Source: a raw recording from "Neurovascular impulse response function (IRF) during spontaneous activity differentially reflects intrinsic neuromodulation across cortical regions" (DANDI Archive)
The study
The authors use widefield imaging of dorsal cortex in awake, head-fixed mice to ask how spontaneous neuronal activity, blood signals and neuromodulator release relate, while pupil, whisking and body movement track arousal.

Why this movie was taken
It is one of many resting-state recordings, not chosen for what it shows, so it may be uneventful. Female Thy1-jRGECO1a mouse Thy1_332, windows over both hemispheres, EEG electrodes, no stimulus. Left: jRGECO1a, population neuronal calcium. Middle: GRAB-NE, norepinephrine. Right: total haemoglobin (blood volume) from reflected light. All show the same field, anterior up (possibly rotated or mirrored), as change from each pixel's clip median: brighter is more, darker less. Black to white: calcium -7.3 to +9.8% dF/F, GRAB -4.0 to +3.6% dF/F, haemoglobin -2.1 to +2.6 uM. The 54 s excerpt has 181 frames, 0.3 s apart; in the middle and right panels every second frame is interpolated. Pupil was 58-68% of eye diameter (recording median 57), widest about 12-30 s; movement peaked near 12, 28 and 40 s. Fluorescence was corrected for haemoglobin absorption, but vessel artefacts can remain; motion and bleaching were not corrected. Single cells are not resolved; spatial scale unknown.

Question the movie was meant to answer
How do calcium, norepinephrine and blood volume vary across cortex and time at rest, and does their relation depend on arousal?

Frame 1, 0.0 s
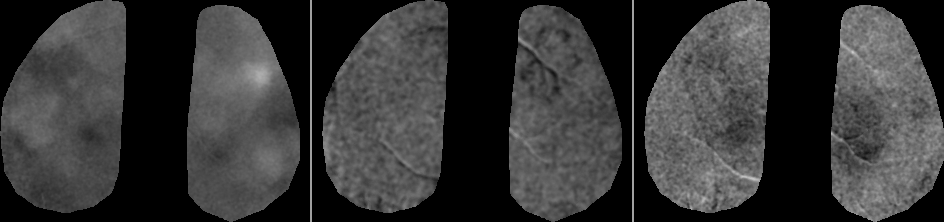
Dorsal cortex in this awake mouse combines three coupled systems. Excitatory neurons, mostly pyramidal cells in Thy1 lines, carry jRGECO1a, so each calcium pixel averages activity from many somata and processes. Locus coeruleus axons branch widely through cortex and release norepinephrine, which GRAB-NE detects outside the cells. Pial and parenchymal vessels set total haemoglobin. In other work, local activity dilates arterioles and raises blood volume about one to two seconds later, while norepinephrine rises with arousal and can constrict vessels. The recording asks whether blood volume follows local neurons, the broader neuromodulatory signal, or a mix that shifts with arousal.

The cortex starts in a fairly quiet, patchy state. Calcium sits somewhat below its clip median across most of both hemispheres, with one focus of raised activity in anterolateral cortex of one hemisphere, probably frontal or sensorimotor, and no equally strong partner opposite. Norepinephrine is low and nearly uniform, consistent with a time before the widest pupil and first movement peak. Blood volume is near its median, except for reduced patches in medial-posterior cortex of both hemispheres; this symmetry suggests shared bilateral control. Thin lines along large vessels in the GRAB-NE map are probably residual absorption or motion rather than transmitter release.

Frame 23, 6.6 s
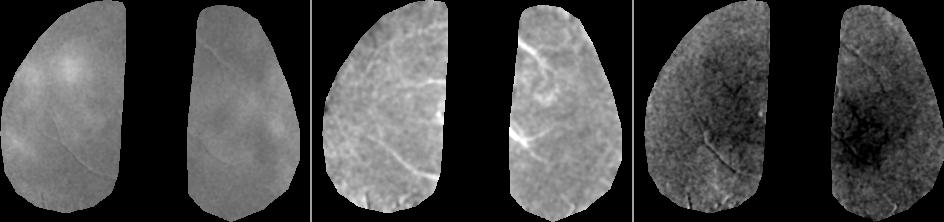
Norepinephrine and blood volume mostly move in opposite directions. Blood volume dips by about 1.2 s, with medial arterioles of both hemispheres standing out as depleted. It rebounds across both hemispheres by 2.4 s, falls back just as low by 3.6 s, partly refills by 4.8 s and drains again by 6.6 s, always most deeply in the same paired medial-posterior territories. GRAB-NE is higher at the dip, lowest at the rebound, jumps by 3.6 s as blood drains, then climbs more slowly and almost uniformly to its highest level here. Such a broad rise fits diffuse locus coeruleus release, perhaps an arousal shift ahead of the 12 s movement peak, and norepinephrine-driven constriction could explain the last drain. However, large vessels in the GRAB map darken at the blood-volume peak and brighten as it falls, so residual absorption or motion probably inflates this opposition.

Lateral neurons of both hemispheres flare at 0.6-0.9 s, then almost the whole cortex falls quiet, deepest near 1.5 s and so before the blood rebound. Activity recovers through shifting foci: the earlier anterolateral site flares again, followed by lateral and frontal patches in the opposite hemisphere. By 6.6 s calcium is slightly above median while blood volume is low, so local activity alone does not explain the fall, although a delayed vascular response may still follow.

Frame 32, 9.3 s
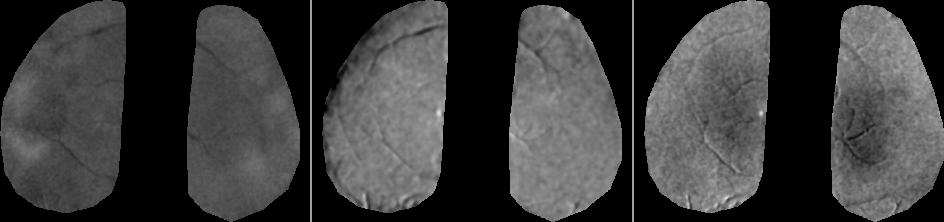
Cortical neurons pass from scattered activity into a broad quiet phase. Calcium foci shift between anterolateral and medial cortex, and by 7.8 s a mirrored pair lights up in medial-posterior cortex, probably coordinated through callosal or shared thalamic input. By 8.4 s calcium is falling across both hemispheres, deepest in lateral patches, and at 9.3 s it remains low apart from weak posterolateral foci. Because blood volume is also low at 8.4 s, extra haemoglobin absorption cannot easily explain that onset; reduced population firing is more likely.

Blood volume partly recovers, dips again at 8.4 s, then refills mainly in lateral and anterior cortex while the medial-posterior territories lag. The refill could be a delayed response to earlier activity, but the paired medial foci lie where blood stays lowest, so local coupling alone fits poorly.

GRAB-NE falls below median by 7.8 s, rebounds to about +1% at 9.0 s, then is dropping again by 9.3 s. Two reversals within two seconds are probably too fast for norepinephrine release and clearance: in hippocampal neurons GRAB-NE needed about 14 s to decay by half (PMC10272411), although sensor versions differ. The 6.6 s peak was therefore not a sustained arousal rise, and residual absorption or motion may contribute strongly.

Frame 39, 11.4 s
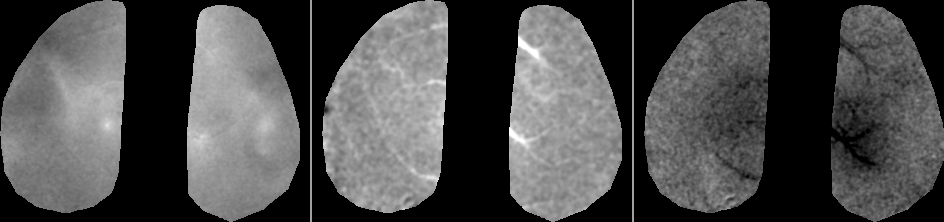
Cortical neurons leave the quiet phase and become broadly active, with the activity shifting from lateral to medial cortex. Lateral patches recover first, and the anterolateral site flares strongly in one hemisphere at 10.2 s. By 10.8 s that site has fallen quiet while medial cortex rises, and by 11.4 s calcium is high across most of both hemispheres, with paired medial-posterior foci. This precedes the 12 s movement peak, so it probably reflects a shift toward arousal and movement.

Blood volume drains after about 9.6 s, first in the paired medial-posterior territories and then more widely; branching vessels there stand out as depleted by 11.4 s. GRAB-NE drops sharply at 9.6 s, then climbs over nearly two seconds. That slower climb fits norepinephrine release and constriction better than the earlier jumps did, but vessels brighten in GRAB-NE as they lose blood signal, so absorption or motion still contributes. Any dilation driven by the new calcium activity is not yet visible.

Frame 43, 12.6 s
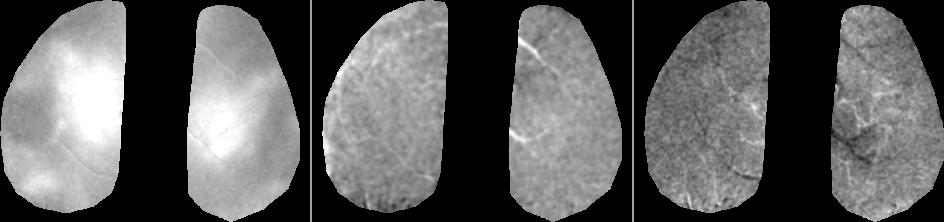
Neurons in medial cortex of both hemispheres fire increasingly together around the movement peak. A posterolateral focus, probably visual or nearby association cortex, flares in one hemisphere at 11.7 s, with a weaker partner opposite. Calcium then builds in medial territories and by 12.6 s saturates the scale there, while lateral patches stay quieter. This pattern probably reflects trunk and limb sensorimotor drive plus arousal. Slight tissue motion edges the vessels but cannot explain so broad a rise.

Blood volume refills from 11.7 s, and by 12.3-12.6 s fine branches stand out in the same medial areas, probably dilating arterioles. Their lag of about 1-1.5 s after the earlier medial calcium rise fits neurovascular coupling; the strongest burst is too recent to have caused the refill. Neighbouring larger branches remain depleted and may be veins.

GRAB-NE falls to median by 12.0 s and is back at its 11.4 s level by 12.6 s, now with blood volume above median. It therefore does not simply mirror blood here, and some norepinephrine release around the movement peak is plausible, although the brief dip argues against a smooth sustained rise.

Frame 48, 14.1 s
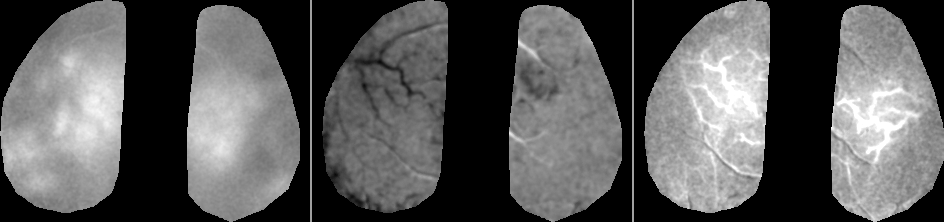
Arterioles supplying the active medial cortex dilate strongly, giving the clearest neurovascular response so far. Calcium there stays near its peak through about 13.5 s, then declines by 14.1 s while blood volume is still climbing, consistent with the dilation following that activity by a second or more. In one hemisphere, blood signal rises first in branches near the midline, then along the trunk and side branches farther anterolateral, with the surrounding tissue filling by 13.8-14.1 s. This order may reflect dilation conducted upstream along endothelium, but branches of the other hemisphere fill together along their length, and thicker vessels or tissue spread could alter the apparent timing. Neighbouring posterior branches stay dark until 13.8 s, supporting the vein reading, though motion edges them.

GRAB-NE falls, more in the hemisphere with the graded filling, and the filling arterioles appear there as dark branches, so residual absorption accounts for at least part of the fall. With the pupil wide, it is not clear evidence of norepinephrine withdrawal. Here blood volume tracks local activity despite high arousal, unlike the earlier dips.

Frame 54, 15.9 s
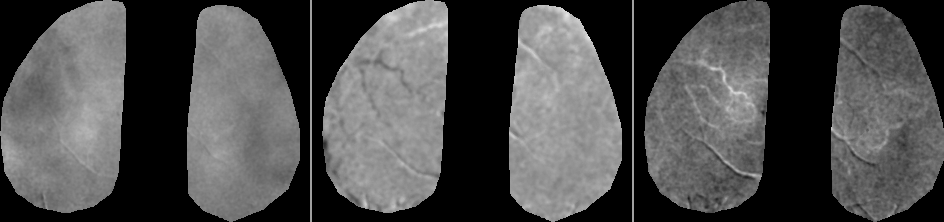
Cortical arterioles now return toward baseline even as neurons fire a second burst. Blood volume peaks at 14.4 s, then falls within about a second. The parenchymal blush fades first, while the medial arterioles hold blood longer, especially in the hemisphere that filled more. By 15.6-15.9 s lateral and posterior tissue is below median. Fading of the earlier response is expected after the 14.1 s calcium decline, but a fall this fast and wide probably adds active constriction or a systemic blood-pressure change.

Medial neurons, quieter at 14.4-14.7 s, flare bilaterally at 15.0-15.3 s, then subside by 15.9 s, with lateral cortex lowest. Any dilation this burst drives would still be due.

GRAB-NE rises in both hemispheres from its 14.4 s minimum, about twice as far in the hemisphere whose arterioles had filled more. Norepinephrine-driven constriction could contribute, but a diffuse release would rise evenly, so this imbalance and the arterioles still showing as dark branches mean absorption remains entangled. The large posterior vessel stays bright as arterioles fade, consistent with late venous drainage, though motion edges it.

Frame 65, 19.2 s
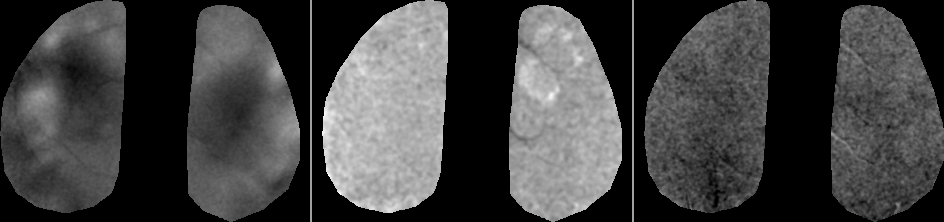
Medial arterioles dilate again, then blood falls below baseline as medial neurons fall quiet. Medial neurons fire another bilateral burst at 16.2-17.1 s; blood volume climbs to a peak at 17.4 s, now strongest in the hemisphere that filled less before. Its fine medial branches brighten, fade by 18.0 s, and by 18.6-19.2 s tissue across the cortex is depleted with the branches no longer distinct. The refill probably combines responses to the 15 s and 16.2 s bursts, but the fast, bilateral drain suggests constriction or a systemic change as well.

Calcium falls after 17.1 s, leaving medial cortex deeply quiet and lateral foci active by 19.2 s, roughly reversing the movement-peak pattern. With blood volume low, absorption cannot easily explain this silence.

GRAB-NE climbs to its highest level so far at 16.8 s, about 1.5 s after the 15 s burst and while blood is already beginning to refill, so it does not merely mirror blood; with the pupil wide, some norepinephrine release is plausible. It then drops about 2% within 0.6 s, probably too fast for clearance, and climbs again by 19.2 s. Bright vessels at 16.8 s and the new patch beside an anteromedial vessel are probably artefact. The large posterior vessel darkens and rebrightens within 1.5 s, weakening the late venous drainage reading.

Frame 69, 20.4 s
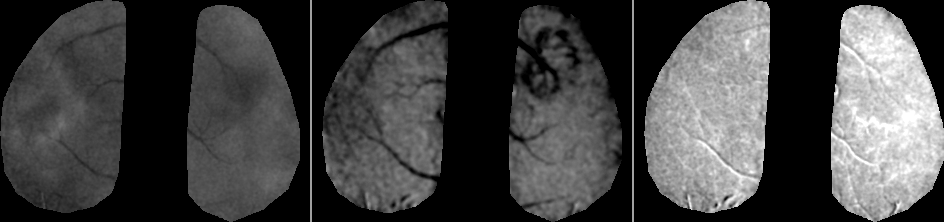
Cortical neurons fall into a broad quiet phase just before the vessels refill. The lateral foci switch off by 19.5 s. Anterolateral cortex in one hemisphere then becomes deepest in calcium through 19.8 s, before activity partly recovers by 20.4 s with a weak lateral focus. Blood volume is still low when this starts, so extra absorption cannot easily explain it, although dark vessels in the calcium map show some residual contamination.

Blood volume rises first in lateral tissue, then surges bilaterally by 20.4 s. The lateral rise could follow the foci seen at 19.2 s. Medial branches fill most strongly in one hemisphere, although medial neurons had been quiet. This probably reflects release from constriction or a systemic pulse more than local activity.

GRAB-NE stays high until 19.8 s, then falls more than 2% by 20.4 s. Its fall follows the neuronal silence and accompanies the refill, so waning norepinephrine could relax arterioles, but the speed is doubtful for clearance, its vessels darken as blood rises, and the anteromedial patch reverses from bright to dark, supporting artefact there.

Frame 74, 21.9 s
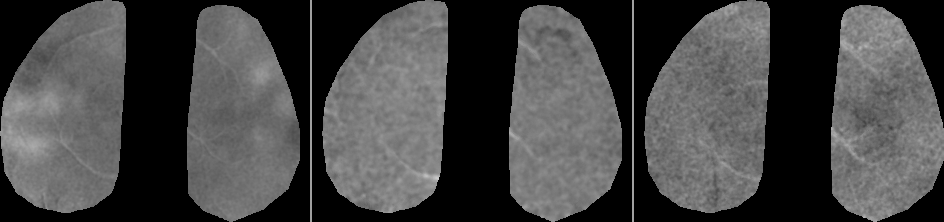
Blood moves from the arterial to the venous side of medial-posterior cortex as the 20.4 s refill collapses. The tissue blush and the winding branches, probably arterioles, fade first and are nearly lost by 21.6 s. Meanwhile, branches converging on the midline fill by 20.7-21.0 s and hold blood through 21.6 s. This lag fits passive venous filling and supports the earlier vein reading, although motion still edges these vessels. By 21.9 s the tissue around the former arterioles is below median, probably from renewed constriction without medial neuronal drive.

Lateral neurons reactivate while medial cortex stays comparatively quiet. Foci shift through lateral cortex of both hemispheres, and by 21.9 s two adjacent ones are strong in one hemisphere, with a weaker anterolateral focus opposite. Any dilation they drive would still be due.

GRAB-NE rises unevenly, dipping slightly at 21.3-21.6 s while blood keeps falling, so it does not simply mirror blood volume. However, its vessels reverse from dark to bright, so its rise is not clear evidence of norepinephrine release.

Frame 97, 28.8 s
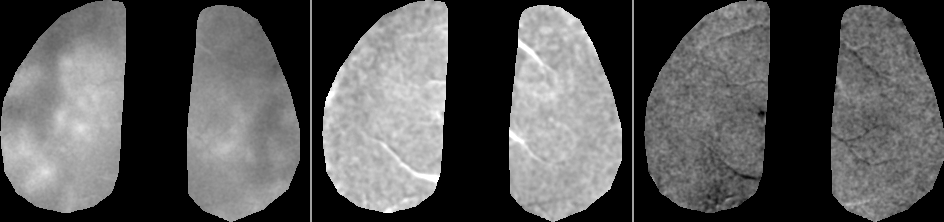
Neurons and blood volume agree only locally here, beneath wide blood swings that neurons do not share. Blood volume is near median at 23.1 s, then drains by 25.2 s, deepest around the medial-posterior arterioles of both hemispheres, where calcium is modest. Blood is back near median by 26.4 s, just as neurons in posterior cortex of one hemisphere, probably visual, fire a strong burst with only a weak partner opposite. That burst is too recent to explain the refill. Blood drains again elsewhere by 27.0 s but stays raised over the burst site through 27.6 s, then drains there too by 28.2 s. This brief, modest local response about a second after the burst fits neurovascular coupling riding on a wider constriction or systemic change.

Neurons fall broadly quiet by 27.6 s, then medial cortex reactivates by 28.2 s and posterior cortex joins by 28.8 s, around the movement peak.

GRAB-NE falls by 26.4 s, but by 27.6 s tissue signal is high while blood is near median and some GRAB vessels are dark, which supports some real norepinephrine release. It nearly reaches its 16.8 s level at 28.8 s with blood volume again near median, so it does not mirror blood then, although the bright GRAB vessels still reflect absorption or motion.

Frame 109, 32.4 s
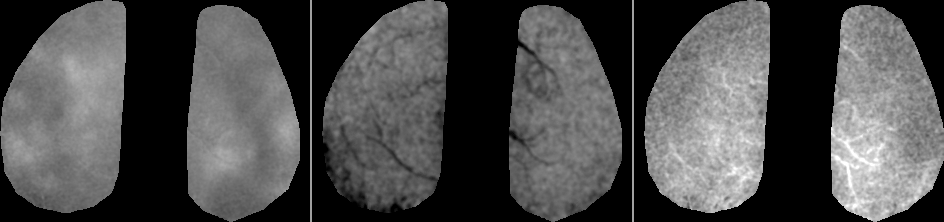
Neurons drive two spatially distinct vascular responses here, again with blood following local activity. Medial neurons of both hemispheres fire strongly at 29.1-29.4 s, around the movement peak, and medial arterioles are already well filled by 29.4-30.0 s, about a second after that activity began to build. A larger burst at 30.6 s spreads into posterior cortex, probably visual. Blood volume is then low outside the medial branches, so the burst is unlikely to be an absorption artefact. By 31.8 s the filling extends posteriorly too, most strongly in one hemisphere. That lag of roughly a second and matching spread fit neurovascular coupling.

By 32.4 s neurons are near baseline and medial arterioles are fading, while posterior tissue and branches converging on the midline hold blood, consistent with venous filling.

GRAB-NE rises by 31.2 s while medial arterioles are filled, so any norepinephrine release did not prevent local dilation. Its steep fall by 32.4 s, with dark vessels, probably includes absorption as well as any waning release.

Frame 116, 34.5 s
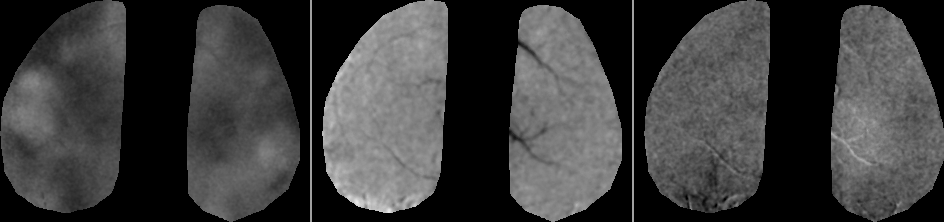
Medial cortex fires one more synchronous burst, and blood then persists mainly over that territory in one hemisphere. As medial neurons of both hemispheres peak at 33.0 s, blood volume is already low across most cortex, so the burst cannot have caused that fall, which probably reflects constriction or a systemic change. By 33.6 s blood partly refills, most clearly around the medial-posterior arterioles of one hemisphere, and this blush outlasts the renewed drain elsewhere. Its place fits local dilation, but the roughly 0.6 s lag is short and the other hemisphere responds weakly despite a similar burst, so lingering blood may contribute.

Medial neurons then fall quiet, while lateral foci emerge by 34.5 s in both hemispheres, repeating the earlier medial-to-lateral reversal.

GRAB-NE leaps by 33.0 s as its vessels flip to bright, probably mostly artefact. Tissue signal then stays raised through the partial refill, with vessels dark again; this better supports some real norepinephrine release, though away from a movement peak.

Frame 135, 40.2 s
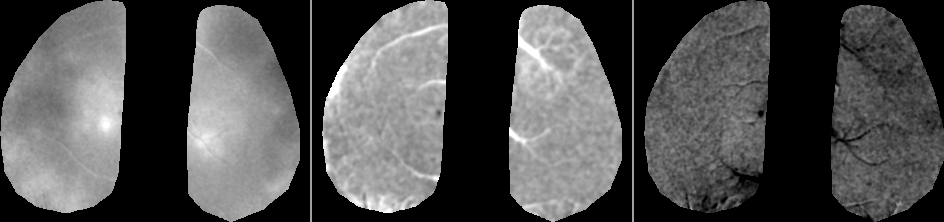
Blood volume and neuronal activity run in near opposition here, repeating the sequence seen before the 12 s movement peak. Neurons fall broadly quiet by 35.4 s, and by 36.3 s medial cortex is deeply silent while anterolateral cortex of one hemisphere and a lateral site opposite stay active. Blood nevertheless refills across both hemispheres, peaking near 37.2 s. The lateral foci may contribute, but so wide a rise better fits relaxation from constriction or a systemic change.

Medial and lateral neurons reactivate by 38.4 s while blood is still high, so absorption cannot easily explain the onset. Activity then concentrates medially in both hemispheres by 40.2 s, at the movement peak, as blood drains and medial arterioles look depleted. Any dilation from this burst is still due.

GRAB-NE is high at 35.4 s with dark vessels and blood near median, probably including real norepinephrine; its fall by 36.3 s could help arterioles relax. Its later climb fits arousal and constriction, but bright vessels again implicate absorption or motion.

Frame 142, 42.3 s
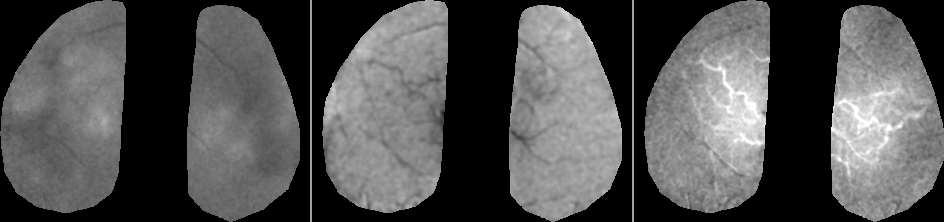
Medial arterioles of both hemispheres dilate strongly after the movement peak, delivering the response still due at 40.2 s. Medial neurons build to a broad burst at 40.5-40.8 s, stronger in one hemisphere and joined there by a posterolateral focus. Blood volume stays low until a faint medial blush at 40.8 s. Winding branches begin to fill at 41.4 s and are full along their whole visible length by 42.0 s, while quieter lateral cortex lags. This roughly one-second delay and medial match fit neurovascular coupling; the near and far parts of the branches fill too closely together to show conducted dilation. Branches converging on the midline are still depleted at 41.4 s and fill later, supporting the vein reading.

At 42.0 s medial neurons of one hemisphere flare again, too late to start this filling, before calcium falls widely by 42.3 s.

GRAB-NE stays high through 41.4 s as filling begins, so any norepinephrine release did not block local dilation. It then falls as arterioles appear dark there, so absorption probably contributes.

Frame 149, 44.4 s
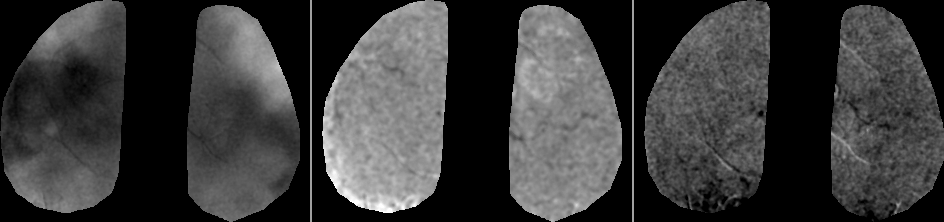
Blood passes from arterioles into veins as the dilation that followed the 40 s movement peak collapses, while neuronal activity swings from medial to anterolateral cortex. In both hemispheres the winding medial arterioles fade by 43.2 s. The branches converging on the midline stay filled longer, as expected of veins. Blood pauses near median to 43.8 s and then falls again, and by 44.4 s the arterioles of one hemisphere stand out as depleted, so this is an undershoot below baseline and probably active constriction. The loss of medial drive likely contributes, but blood is also low over active anterolateral cortex, where any dilation is still due.

Medial neurons fall deeply quiet as an anterolateral focus flares at 44.1 s, becoming bilateral by 44.4 s. Blood is low almost everywhere, so absorption cannot explain this contrast.

GRAB-NE rises from its 42.6 s minimum to a peak at 43.8 s, while blood is near median, then falls back by 44.4 s as blood drains. It therefore does not mirror blood here. A brief norepinephrine rise ahead of the constriction is possible, although absorption or motion probably brightens the posterior rim.

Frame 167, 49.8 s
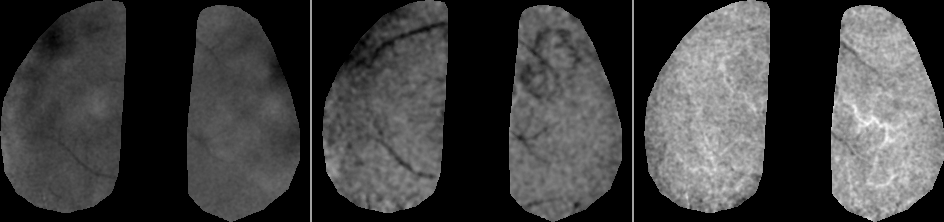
Medial arterioles dilate twice without strong medial neuronal drive, each time after a cortex-wide silence. After the anterolateral burst at 44.4 s, neurons fall broadly quiet by 44.7-45.3 s, and blood refills by 46.2 s. The burst may contribute, but blood rises well beyond its territory and fine medial arterioles of one hemisphere also fill. Lateral neurons of both hemispheres then reactivate, the foci shifting posteriorly by 48.0 s, while blood drains, deepest medially.

Blood reaches its lowest level yet at 48.6 s, and by 48.9 s neurons fall quiet across almost all cortex, the deepest silence here. With blood still low, extra haemoglobin absorption fits poorly, although dark vessels in the calcium map show contamination. Blood then recovers and surges bilaterally by 49.8 s, brightest in the winding medial arterioles, while calcium is still low. As at 20.4 s, release from constriction or a systemic pulse fits better than local coupling.

GRAB-NE peaks at 45.0 s and at 48.6 s, falling below median within about a second of each silence as blood refills. Waning norepinephrine could relax arterioles, but a 2% fall in 0.6 s is doubtful for clearance. After 48.6 s the vessels flip from bright to dark while blood is still low, so motion or window optics probably contribute, and not only absorption.

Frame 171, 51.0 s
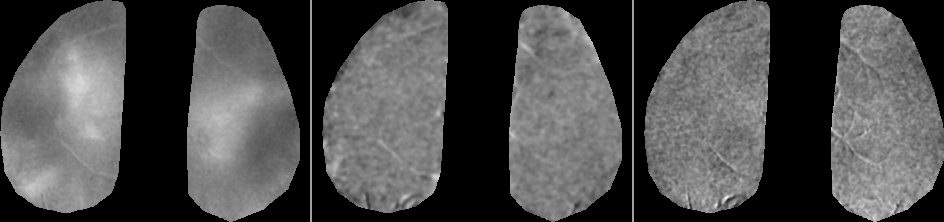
Medial cortex leaves its long quiet phase in a synchronous burst just as the dilation that came without neuronal drive fades. Neurons stay mostly silent through 50.4 s, with only weak passing foci. Calcium then rises broadly at 50.7 s and becomes strong medially in both hemispheres by 51.0 s, with a posterolateral focus in one, while lateral patches stay low. Falling blood could lift the signal slightly, but its near-uniform loss cannot produce this pattern. Body movement averages about three times its recording median over 50-52 s, so the bilateral match again fits movement-related sensorimotor drive plus arousal.

The winding medial arterioles begin to fade by 50.4 s, before the burst, and by 51.0 s they are hardly distinct while tissue blood is still slightly above median, so any dilation this burst drives is still due. Motion edges the branches converging on the midline, so their brightness is not good evidence of venous filling.

GRAB-NE stays low at 50.4 s although blood is already fading, then rises toward median by 51.0 s. Norepinephrine release therefore did not visibly lead the fading of the dilation, and the fading anteromedial rings again point to artefact.

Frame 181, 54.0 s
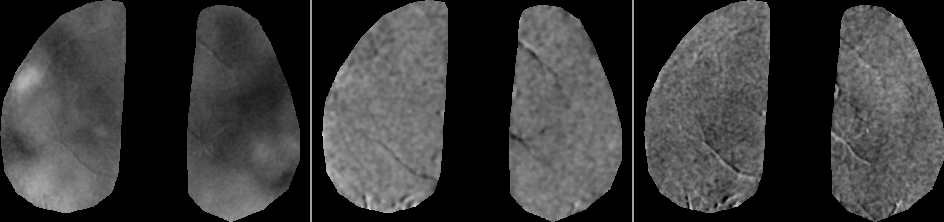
Medial arterioles of both hemispheres dilate about a second after the medial burst begins, delivering the response still due at 51.0 s. Medial neurons peak near 51.6 s, when blood is only starting to rise, and winding branches and surrounding tissue are fullest by 52.2 s. Both hemispheres then drain: by 52.8 s medial tissue is back near median. A smaller blush at 53.4 s, clearer in one hemisphere, comes while its neurons are quiet and blood rises elsewhere too. The first filling, matched in place and delay, supports local neurovascular coupling; the later blush does not.

Calcium is near median by 52.2 s and clearly low by 52.5 s, probably because the shared medial drive ends. Lateral foci then emerge, the strongest anterolateral in one hemisphere by 54.0 s, repeating the medial-to-lateral reversal. Medial tissue drains below median by then as branches converging on the midline brighten, consistent with venous filling, though motion edges them.

GRAB-NE tissue signal reaches a modest peak at 51.6 s, is near median at 52.2 s when the arterioles are fullest, and falls with blood at 54.0 s. It therefore neither mirrors blood consistently nor gives clear evidence of sustained norepinephrine release, and the vessels' flip from bright to dark still marks artefact.

